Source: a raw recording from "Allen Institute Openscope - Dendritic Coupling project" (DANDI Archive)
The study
The project images layer 2/3 or layer 5 pyramidal neurons in awake, head-fixed mice free to run on a wheel, at two depths at once. It asks whether coupling between apical dendrites and cell bodies depends on how well visual input matches predictions.

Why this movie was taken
It samples natural movies played in their habitual forward direction. Female mouse 655042 (Cux2-CreERT2;Camk2a-tTA;Ai93, 98 days), primary visual cortex; two-photon GCaMP6f in layer 2/3 pyramidal neurons, brighter when calcium rises. Left: nominal 50 µm, aimed at apical dendrites (may include upper somata). Right: nominal 150 µm, aimed at cell bodies. Bright cells can ghost at the same spot in the other panel. Clip 0 to 50.27 s, 160 frames, about 0.32 s apart (9.5 Hz, 3 raw frames averaged, so fast events are blurred). Motion-corrected and denoised by the authors; fixed contrast, separate per panel; scale not recorded. Movies: 'worms' 0.8-9.8 s, 'flower' 10.8-19.8, 'Touch of Evil' 20.8-29.8 and 30.8-39.8, 'worms' 40.8-49.8, blank screen between. Running: near 0 cm/s until about 22.5 s, then mostly 16-55, with a dip to 4 at 37.5-40 s and about 0 after 47.5 s.

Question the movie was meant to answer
How does activity in each plane vary, if at all, with the movies, blanks and running?

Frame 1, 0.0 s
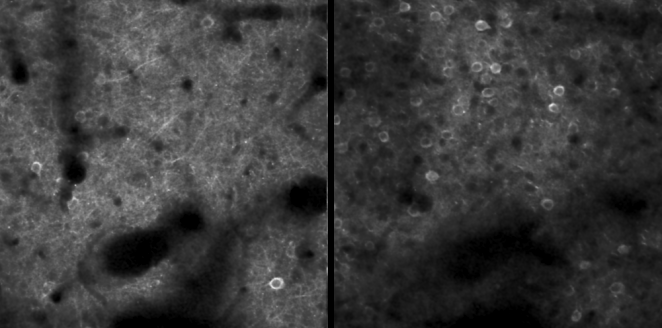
Layer 2/3 pyramidal neurons in visual cortex receive feedforward visual drive mainly on basal and proximal dendrites, while apical tufts reaching toward layer 1 receive much of the feedback and neuromodulatory input. Spikes and dendritic events admit calcium, which GCaMP6f reports as brightening, so the two depths sample different compartments of this population, though not necessarily the same cells. The experiment asks whether familiar forward movies, blanks and running change activity in each compartment; running is known from other work to raise gain in many V1 neurons.

The mouse is now still, with a blank screen. The shallow plane is a dense felt of fine processes with a few longer dendritic segments, one apparently leaving a dim soma, so this depth also catches upper layer 2 cell bodies. The deeper plane holds many somata, ring-shaped because the indicator is largely excluded from nuclei. Blood vessels carry no indicator and also shadow the tissue beneath, leaving dark gaps at both depths.

Only a minority of somata are bright, consistent with sparse firing, but a single frame cannot separate recent spiking from high expression or resting calcium. The brightest shallow soma has a faint ring at the matching deep position, possibly a ghost. This frame is the baseline.

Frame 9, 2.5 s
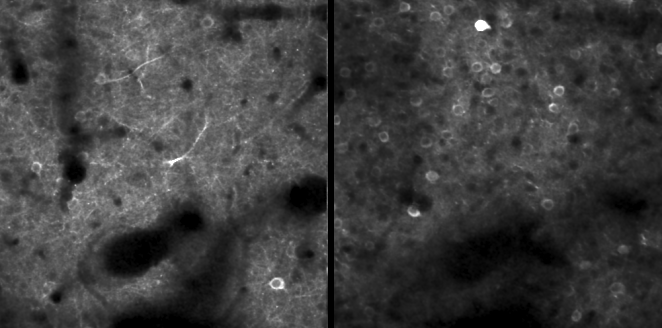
A few neurons fire strongly around the start of the first movie, while most of the population stays near baseline. With the mouse still, running cannot explain this. One deep soma is already brightening at 0.6 s, in the blank or just as 'worms' appears at 0.8 s, and stays saturated from 1.3 s through 2.5 s. GCaMP6f decays over a few hundred milliseconds in other work, so repeated spiking is likely, although the clipped display hides its time course. A rise this early is awkward for a visual onset response; firing that began spontaneously and carried into the movie fits at least as well, though frame averaging and denoising blur the order.

Shallow dendrites join later. The process running from the dim upper soma begins brightening at 2.2 s and shows its branches by 2.5 s, when a second, thicker dendrite also lights along its length. Such extended calcium entry is probably backpropagating spikes, though local dendritic spikes could contribute. A deep soma beside a vessel brightens at 2.5 s, but shared timing does not show it owns either dendrite. The diffuse neuropil signal changes by only a few percent, so activity remains sparse at both depths.

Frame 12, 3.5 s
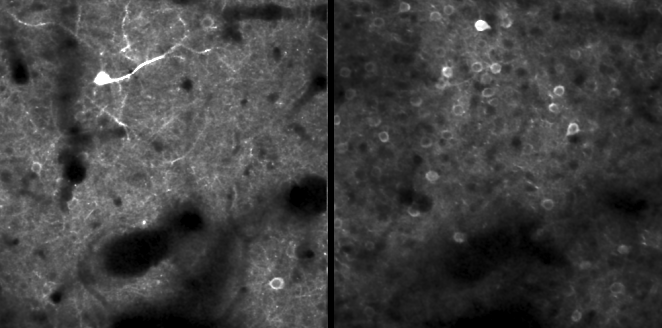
The upper layer 2 neuron fires strongly, and calcium rises throughout its visible arbor while its neighbours follow separate time courses. Its main dendrite is nearly saturated at 2.8 s, when the soma is still a ring; by 3.2 s the soma is filled in, and fine branches around it have lit up too. This probably reflects a burst of somatic spikes backpropagating into the dendrites. The dendrite's lead need not mean a dendritic origin, because thin processes have more membrane per volume and their calcium rises faster; at this sampling rate a local dendritic spike remains possible.

The short branch meeting this dendrite fades while the dendrite stays bright, so my earlier reading of it as the dendrite's own branch is doubtful; it may be a crossing process.

The thicker dendrite also decays, slightly after the deep soma beside the vessel. Two other deep somata brighten, at 3.2 and 3.5 s. With 'worms' continuing and the mouse still, different cells are active in turn, whether driven by the scene or spontaneously.

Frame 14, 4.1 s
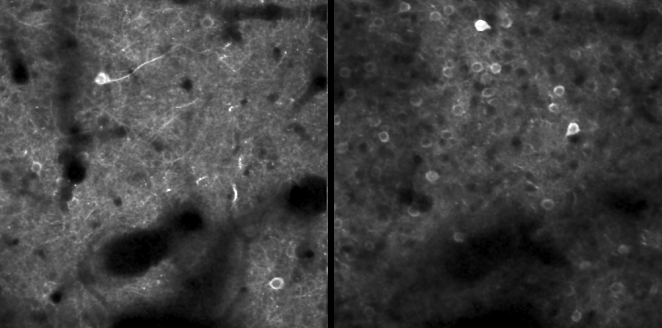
The upper layer 2 neuron is clearing calcium from its burst, thinnest processes first. Its distal dendrite and nearby fine branches have largely faded by 3.8 s, while the soma and proximal dendrite stay saturated; by 4.1 s the soma is a ring again and the dendrite much dimmer. This order probably reflects surface-to-volume ratio: pumps in the membrane empty a thin process faster than a cell body. Little or no new spiking seems to be refilling it, although 'worms' is still playing.

As it fades, a different set of dendrites activates. Short segments above the large vessel begin brightening at 3.8 s, and by 4.1 s several more are lit to one side of the fading neuron. They may be pieces of one tuft weaving through the plane, or several cells'. A triangular deep soma roughly beneath them also peaks at 4.1 s, but it has been rising since 3.2 s, before any of them lit, so it is only a weak candidate parent and nothing traces the connection. Another deep soma dims, while the early responder stays bright.

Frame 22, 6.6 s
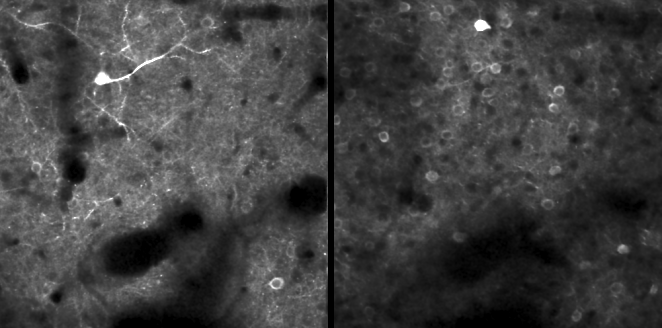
The upper layer 2 neuron fully clears its first burst and then fires a second, stronger-looking one. Its soma falls to a faint ring by 5.1 s and stays there until 5.7 s; calcium is rising by 6.3 s, again clearest along the main dendrite, and saturates soma and dendrite by 6.6 s. Distal forks and fine branches on several sides light with it, a second joint activation that suggests many belong to this cell, dipping in and out of the plane. Somatic spikes backpropagating through the arbor remain the likeliest cause. Processes farther away, toward the large vessel, may belong to another neuron.

The dendritic segments above that vessel also fade, then relight at 5.4 to 5.7 s, while the triangular deep soma stays dim. That further weakens the idea that it is their parent, although local dendritic spikes could also explain the mismatch.

The early deep responder is not firing at one steady rate: it dims between 5.4 and 6.0 s and saturates again by 6.3 s, so spiking slowed and resumed. The diffuse neuropil signal falls by a few percent as the first burst clears and turns up again at both depths before the second, so a weak shared swing accompanies these sparse bursts. With the mouse still and 'worms' playing, they could be scene-driven or spontaneous.

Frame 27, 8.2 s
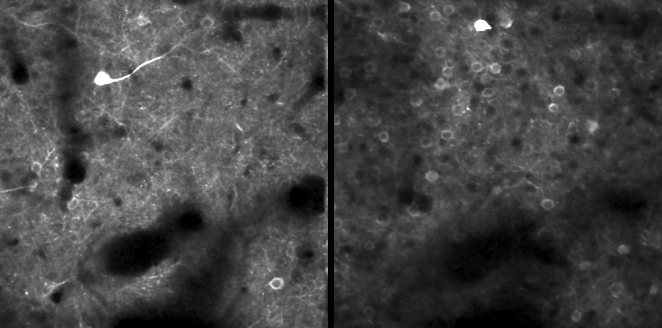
The upper layer 2 neuron's second burst peaks at about 7.0 to 7.3 s and then begins to clear. By 8.2 s its fine branches have nearly returned to baseline, while the soma and proximal dendrite remain saturated. This repeats the thin-first order of the first burst, supporting a surface-to-volume explanation, though weak ongoing spiking could also keep the soma bright. The fine processes around the soma rise and fall with it again, strengthening the case that they are its own.

A segment beyond the main dendrite's distal fork behaves differently: it is still bright at 7.9 s, when the processes near the soma have dimmed. It may reflect a local dendritic event or belong to another cell.

A different set of segments above the large vessel, near the descending vessel, rises from 6.3 s, peaks at 7.0 s and then fades. At 7.3 s a forked process beside the descending vessel lights together with a thin process at the field's edge. In the deeper plane, the early responder stays saturated and its neighbour brightens from 7.3 s. Identifiable events remain few and staggered, but the diffuse neuropil signal climbs at both depths to its highest level so far at 8.2 s, so weak activity is probably spread across many processes. Crosstalk or scattered light could inflate the match between planes. None of this needs running.

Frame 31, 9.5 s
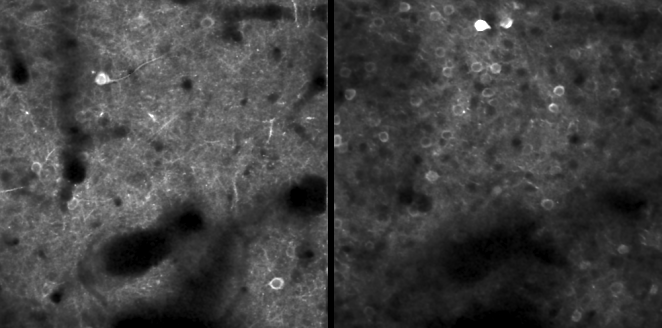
A second upper layer 2 neuron, beside the descending vessel, fires briefly while the first one finishes clearing its burst. Its soma and a thin side process brighten together at 8.5 s; the process fades by 8.9 s with the soma still bright, and the soma is a dim ring again by 9.5 s. This smaller, shorter event probably reflects fewer spikes, and it repeats the thin-first clearing in another cell. The forked process and the field-edge process peak together at 8.5 s too, for the second time; they lit at 7.3 s without this soma, so they are probably not its own.

The first neuron's dendrite is thin and dim by 9.2 s and its soma a ring by 9.5 s, so it has had little or no new spiking.

From 9.2 s scattered shallow dendrites on the far side of the plane light up, and the deep soma next to the early responder brightens again. Their parentage is unknown. The early responder remains saturated. Late in 'worms', without running, strong events still pass between sparse cells, but they ride on a shared rise: the diffuse neuropil signal peaks at both depths around 8.2 to 8.9 s and then subsides.

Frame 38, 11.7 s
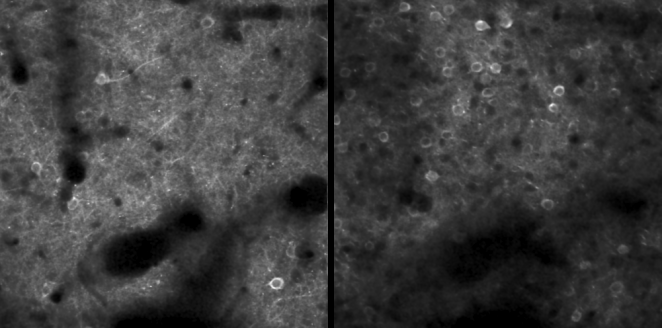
The early deep responder's strong activity winds down as 'worms' ends. It is still bright but starts dimming between 9.8 and 10.1 s, right at the 9.8 s offset, is clearly dimmer by 10.7 s and returns to a grey cell body by 11.7 s. Stopping with the scene suggests scene-linked drive, but the firing began no later than onset, and saturation hides when it actually slowed. Its neighbour behaves differently, peaking in the blank at 10.4 s before fading. The first upper layer 2 neuron keeps clearing calcium without another burst.

Shallow dendrites remain active in the blank: segments above the large vessel flash at 10.1 s, and at 10.4 s the forked process relights with the field-edge process, their third pairing, beside another short segment. These events need no movie on screen, though an offset response is possible. At 11.1 s the far part of a thin process nearby peaks while the adjacent soma stays dim, suggesting local calcium entry or another cell's dendrite. All have faded by 11.7 s.

Around the start of 'flower' at 10.8 s, one deep soma brightens briefly, at 11.1 s, but no population-wide onset response appears; the diffuse neuropil signal is falling. The mouse remains still.

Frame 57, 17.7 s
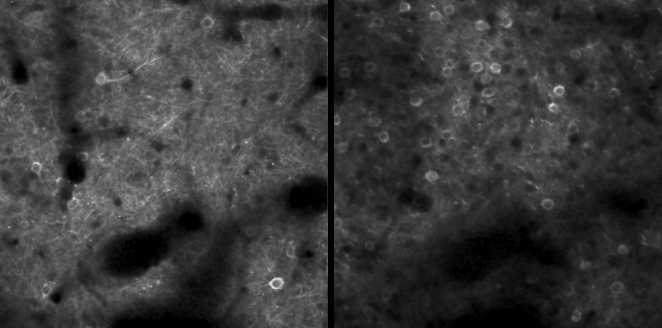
The upper layer 2 neuron fires two separate bursts during 'flower', so its activity is not specific to 'worms'. Calcium fills its dendrite at 13.6 s and its soma by 13.9 s, and fine branches near the dendrite and the segment beyond its distal fork light too, further supporting their shared parentage. By 14.5 s most of that calcium has cleared, faster than after the 'worms' bursts, probably because firing stopped sooner. At 16.4 s the soma and main dendrite reach almost the same brightness again, yet those branches and the distal segment stay near baseline. Similar somatic calcium thus reached different extents of the arbor; weaker spread into the branches, through fewer spikes or dendritic inhibition, could explain this, with brief branch events blurred by frame averaging as an alternative. The soma is a dim ring again by 17.7 s.

A deep soma beside the large vessel's shadow is bright at 13.6 s and gone by 14.5 s. Point-like shallow spots at 15.8 s may be local calcium events or cut dendrites.

The early deep responder stays at rest throughout, consistent with a preference for 'worms' but not proof of one. With the mouse still, the diffuse neuropil signal rises a little with each burst and has sunk by 17.7 s, below its level under 'worms', and strong firing is rarer at both depths.

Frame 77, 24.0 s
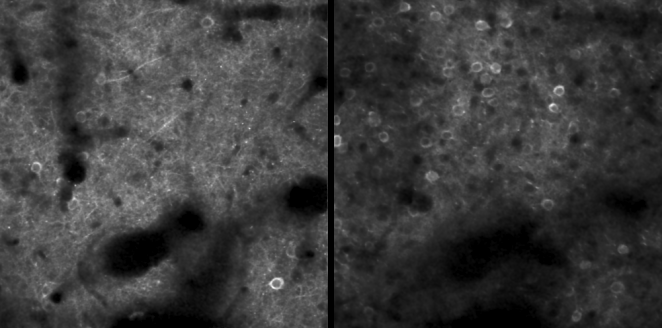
Running begins at about 22.5 s without quickly recruiting the population: at 23.1 and 24.0 s the diffuse neuropil signal has only recovered a small dip and isolated cells are active at depth. Locomotor gain, known from other work in V1 (PMC5030095), may be too small or too slow to show here, or may act only on cells already driven.

The upper layer 2 neuron fires again just before 'Touch of Evil' starts. Its soma, dendrite and the segment beyond its distal fork are brightest at 20.6 s and already fading at 20.9 s, so this burst belongs to the blank rather than to the 20.8 s onset. The distal segment lit here although the soma was far dimmer than at 16.4 s, when it did not, so somatic brightness alone does not set how far calcium spreads. A deep soma at the field's edge also starts rising in the blank, from 20.2 s, peaks at 21.2 s and fades more slowly, perhaps after more spikes.

Around the start of running, one deep soma is bright at 22.8 to 23.1 s, and a second, separate field-edge soma at 24.0 s, while the upper neuron stays quiet. Shallow point-like spots, some in a row, brighten at 23.1 s and fade by 24.0 s. They are probably boutons or dendrites crossing the plane, active briefly, though movement in depth could contribute.

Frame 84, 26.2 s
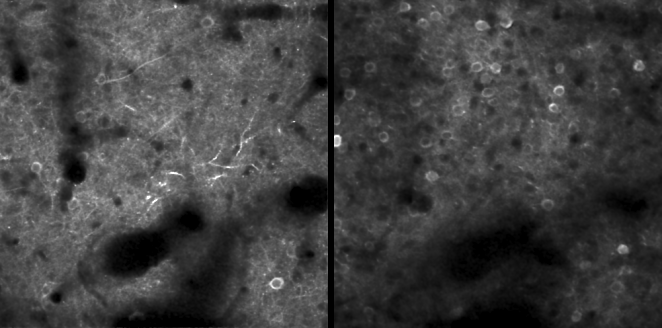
Dendrites across the shallow plane take in calcium almost together at 26.2 s, after more than three seconds in which running alone recruited little. A curved segment above the large vessel begins brightening faintly at 25.9 s; one frame later it is saturated, with branched processes on both sides of it and isolated segments farther away. The branches nearest one another could be one neuron's tuft, filled by backpropagating spikes or a dendritic spike, but the wide spread suggests several cells. The upper layer 2 neuron takes no clear part: its soma and main dendrite are no brighter than at rest earlier in this showing.

Two deep somata on the opposite side of their plane brighten in that frame. The early responder of 'worms' rises modestly from 24.3 to 25.3 s and fades, and the field-edge soma that was bright at 24.0 s refires at 25.6 s, before the dendrites. Vessels and inactive somata keep their appearance, making a depth shift an unlikely cause. The diffuse neuropil signal climbs several percent at both depths from about 25.3 s, so the dendrites join a broader rise. 'Touch of Evil' may be driving these cells together, perhaps with locomotor gain, but one trial cannot separate the two.

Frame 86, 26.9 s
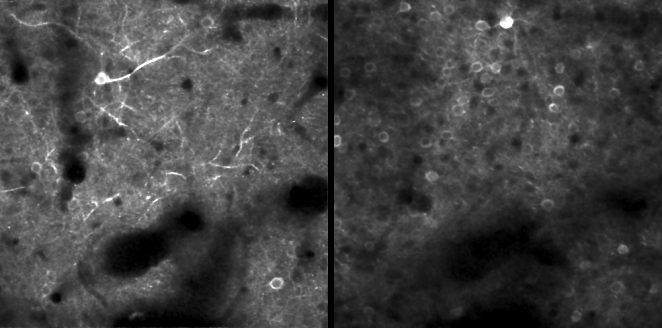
The upper layer 2 neuron fires its strongest-looking burst since running began, starting from rest. Its soma has barely begun to rise at 26.6 s; by 26.9 s soma and main dendrite are near saturation, and the fork, fine branches around the soma and a thin process reaching past the descending vessel have lit too. This is probably a spike burst that backpropagates widely; distant pieces may belong to other cells. One short segment below the soma was bright at 26.2 and 26.6 s but dims as the burst arrives, so it more likely reflects another cell or a local event.

The dendritic surge is at its widest at 26.6 s, just before this burst. The dendrites above the large vessel then fade as others light beside the descending vessel. At depth, the soma next to the early responder jumps to saturation at 26.9 s, while the field-edge soma dims. Strong activity is thus passing between cells within a few hundred milliseconds, over a diffuse neuropil signal that keeps rising at both depths, so this is the nearest thing to a population event since 'worms'. Running and 'Touch of Evil' both continue, so neither can be credited alone, and this neuron burst just as visibly while the mouse was still.

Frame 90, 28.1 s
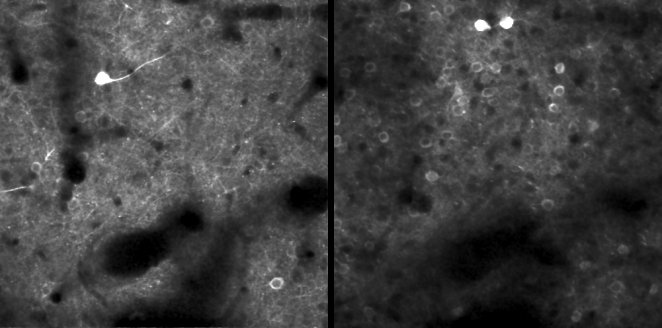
The upper layer 2 neuron completes its burst and then clears calcium from the arbor inward. Its soma saturates and its fine branches look brightest at 27.2 s; the branches fade steadily from 27.5 s, and by 28.1 s only the soma and a thinned main dendrite remain bright. This again fits faster extrusion from thin processes, though a few later spikes could prolong the soma's signal. The distal fork and the process past the descending vessel fade alongside the nearby branches, making them more likely its own.

The dendrites above the large vessel have mostly cleared by 27.5 s, whereas the forked process beside the descending vessel stays bright longer and is therefore probably another cell's. The field-edge process lights and fades with it, their fourth pairing.

At depth, the early responder of 'worms' fires strongly again: still a ring at 27.2 s, it saturates by 27.5 s and holds through 28.1 s beside its already saturated neighbour, probably through repeated spiking. Its activity is therefore not specific to 'worms', nor to rest. Another deep soma flashes briefly at 27.2 s. Recruitment remains staggered; the widespread dendritic activity ends and the diffuse neuropil signal begins to subside although running and 'Touch of Evil' continue, so neither sustains them on its own.

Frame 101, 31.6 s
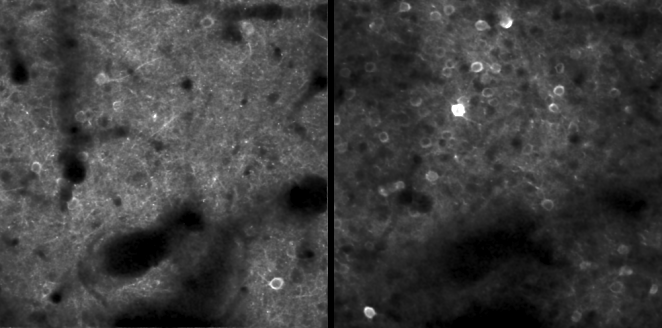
Firing passes to new cells as the first 'Touch of Evil' ends, the screen blanks and the second showing begins at 30.8 s, while running continues. The early responder and its neighbour dim from 28.5 s. Another deep soma rises from 28.1 s as they fall, stays bright through 29.7 s and is a dim ring by 31.0 s. An upper soma beside a shallow vessel brightens from 28.8 s and remains active through the blank.

At 30.0 s, about 0.2 s into the blank, the forked process beside the descending vessel relights with the field-edge process, and both peak at 30.4 s. This fifth pairing strengthens the case that both belong to one cell. The upper layer 2 neuron rises slowly through the blank and peaks modestly at 31.0 s, in the soma with little spread along its dendrite.

One of two touching deep somata is already rising in the blank at 30.4 s and bright by 30.7 s, when a corner soma brightens too. Starting before or right at onset, neither is simply a response to the new showing. By 31.6 s the first soma's partner saturates while the first dims, so touching cells fire separately. The diffuse neuropil signal stays raised, with no clear step at either blank or onset.

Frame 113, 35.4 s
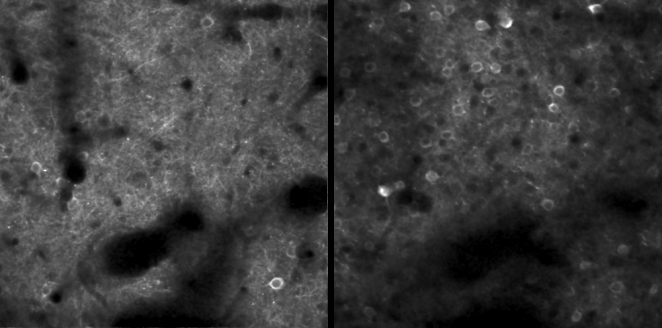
Individual layer 2/3 neurons keep taking turns firing through the second 'Touch of Evil', with brief and sustained events side by side. The deep soma saturated at 31.6 s has largely faded by 32.2 s, so its firing probably stopped quickly. The early responder of 'worms' and one other deep soma are bright at 32.2 s, remain so through 32.9 s and then fade, probably after more spikes. The responder fired 6.7 s into the first showing but only 1.4 s into this one, so no fixed scene is driving it. Another soma appears at 33.2 to 33.5 s. By 34.1 s a soma beside a vessel brightens along with a thin process leading away from it. It is still bright at 35.4 s; the process is probably a basal dendrite filled by backpropagating spikes. A soma at the top edge is bright over the same span.

Shallow segments flash separately, near the large vessel and the bright upper soma at 32.2 s and near the top vessel at 34.5 to 34.8 s. The upper layer 2 neuron only clears its modest rise. Running continues while the diffuse neuropil signal sinks by several percent at both depths, so the two do not move together. The first showing's dendritic surge came 5.4 s in, so a scene-locked repeat would be due near 36.2 s.

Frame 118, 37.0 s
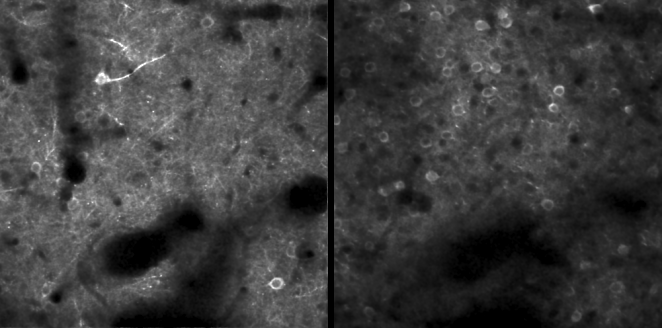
The upper layer 2 neuron bursts at nearly the same point in the repeated 'Touch of Evil' as in the first showing, about 6.2 s after onset versus 6.1 s. Its soma and main dendrite are only slightly brighter at 36.7 s and strongly lit at 37.0 s, probably as a spike burst backpropagates. A thin process along the descending vessel shows at 36.7 s, and the forked process there lights by 37.0 s, also 6.2 s in versus 6.1 s. A scene could drive both, though two showings, both during running, and this neuron's frequent bursting leave chance possible; the fork also lit about 6.5 s into the first 'worms', a different movie.

The repeat is partial: the dendrites above the large vessel, which surged at 5.4 s, stay quiet around 36.2 s. A short segment near the upper neuron is already bright at 36.7 s, before its soma, so it may be another cell's or a local event. The segment beyond the distal fork, lit in the first showing's burst, does not light now, so this burst spreads less far.

At depth, the soma beside the vessel has largely cleared its calcium by 36.7 s and the early responder and its neighbour, which saturated late in the first showing, do not. The diffuse neuropil signal rises only slightly with the burst.

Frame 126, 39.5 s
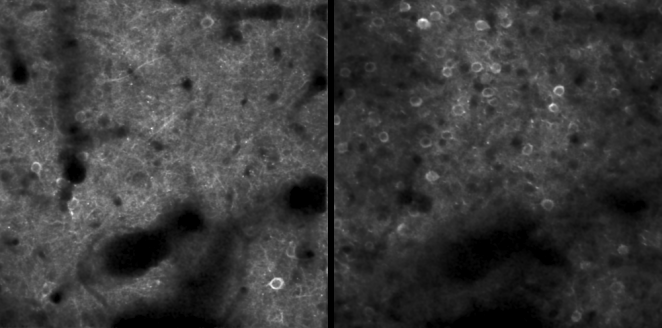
The upper layer 2 neuron finishes its burst and clears calcium as the mouse slows from about 37.5 s. Its soma fills in by 37.3 s, then both soma and dendrite dim from 37.9 s; at 39.5 s the soma barely stands out, so there was little or no new spiking. A short segment above its dendrite is already fading at 37.3 s, which favours another cell or a local event.

The forked process beside the descending vessel brightens with the field-edge process at 37.3 s, and both have largely faded by 37.9 s. This sixth pairing strengthens the case for one parent cell. The shallow plane then quiets, but it cleared at a similar point in the first showing while running continued, so slowing need not be the cause.

Slowing does not stop firing at depth: one soma saturates by 37.9 s and fades from 38.6 s, as another rises and stays bright to 39.5 s. The diffuse neuropil signal shifts by only a few percent.

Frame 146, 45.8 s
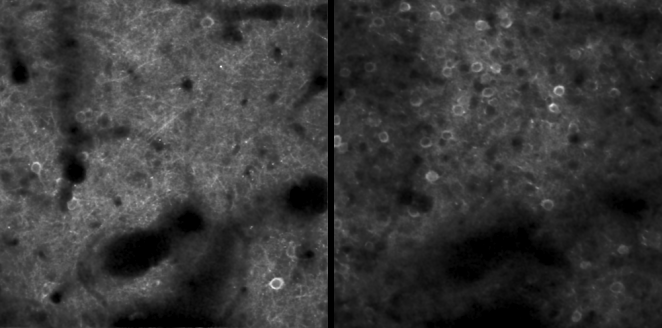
The repeat of 'worms' fails to recruit the cells that marked its first showing. The early deep responder fired through most of that showing, yet now it only brightens modestly in the blank at 40.2 to 40.5 s and is back at rest by 41.1 s; no deep soma is saturated from 41.7 to 45.8 s. The upper layer 2 neuron is also quiet at 43.6 s, when its first burst would be near its peak. Since the responder also fired strongly in both 'Touch of Evil' showings, its first episode was probably not a fixed response to 'worms': it may have been spontaneous, adapted since, or been altered by running, since the first showing came while the mouse was still.

Other cells fire instead. In the blank at 40.5 s, just after running picks up, dendritic segments above a large vessel flash and a deep edge soma brightens; it is still bright at 41.7 s and a ring by 42.7 s, so 'worms' did not start it. Two deep somata fill in by 42.7 s and clear by 43.6 s, another brightens at 44.9 s, and the edge soma's neighbour at 45.8 s. The diffuse neuropil signal falls at both depths to its lowest level so far by about 45 s, despite running at over 20 cm/s, so running is not enough to raise it.

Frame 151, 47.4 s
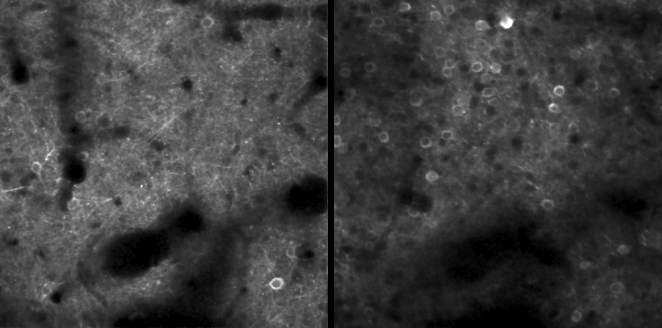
A chain of dendritic segments above the large vessel takes in calcium together, late in the repeated 'worms', without any upper soma joining. The segments appear across much of the shallow plane at 46.8 s, are fading by 47.1 s and have largely cleared by 47.4 s. Their alignment suggests one tuft filled by backpropagating spikes or a dendritic spike, though several cells remain possible; some of the same segments lit together in the surge at 26.2 to 26.9 s. The far part of a thin process lights with them while the soma at its near end stays a ring, as at 11.1 s, so it probably belongs to another cell. It also brightened about 6.2 s into the first showing, against 6.0 s now, but it lit at a similar delay in 'Touch of Evil' too, so this timing is not specific to 'worms'.

As the chain clears, the forked process beside the descending vessel lights with the field-edge process, a seventh pairing that again favours one parent.

At depth, the early responder's neighbour brightens strongly at 47.1 s and holds, probably through a spike burst, while the responder itself stays at rest; it lies far to the side of the chain, making it an unlikely parent. The diffuse neuropil signal is climbing again at both depths as these events begin.

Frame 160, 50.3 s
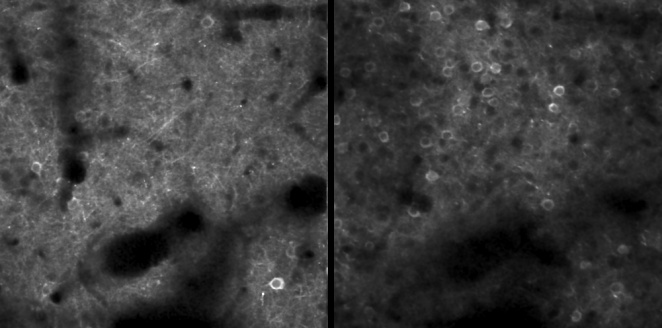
Layer 2/3 neurons keep firing sparsely and in turn as the mouse stops running and the repeated 'worms' ends at 49.8 s. The forked process and the field-edge process peak together at 47.7 s and are near baseline by 48.4 s, further supporting one parent. Adjacent compact spots beside the descending vessel instead stay bright until 48.7 s, so they are probably another cell's processes or local events. At 48.1 s dendritic segments flash in widely separated places, including beneath the large vessel, without an upper soma filling in.

At depth, the responder's neighbour dims by 48.1 s. The soma beside a vessel that fired 1.7 s into the first 'worms' saturates at 48.4 to 48.7 s, 7.6 s into this one, and is a ring by 49.3 s, when the early responder itself finally brightens, briefly. In the blank, a thin process below the brightest upper soma lights, alongside isolated segments near the top vessels by 50.3 s.

Across the clip, strong activity changed cell by cell, over a diffuse neuropil signal that swung by several percent at both depths together. It was highest in the first 'worms' and midway through the first 'Touch of Evil', and lowest in the repeated 'worms', with no consistent step at movie onsets, blanks or running. With two movies repeated once each, scene locking is not established.

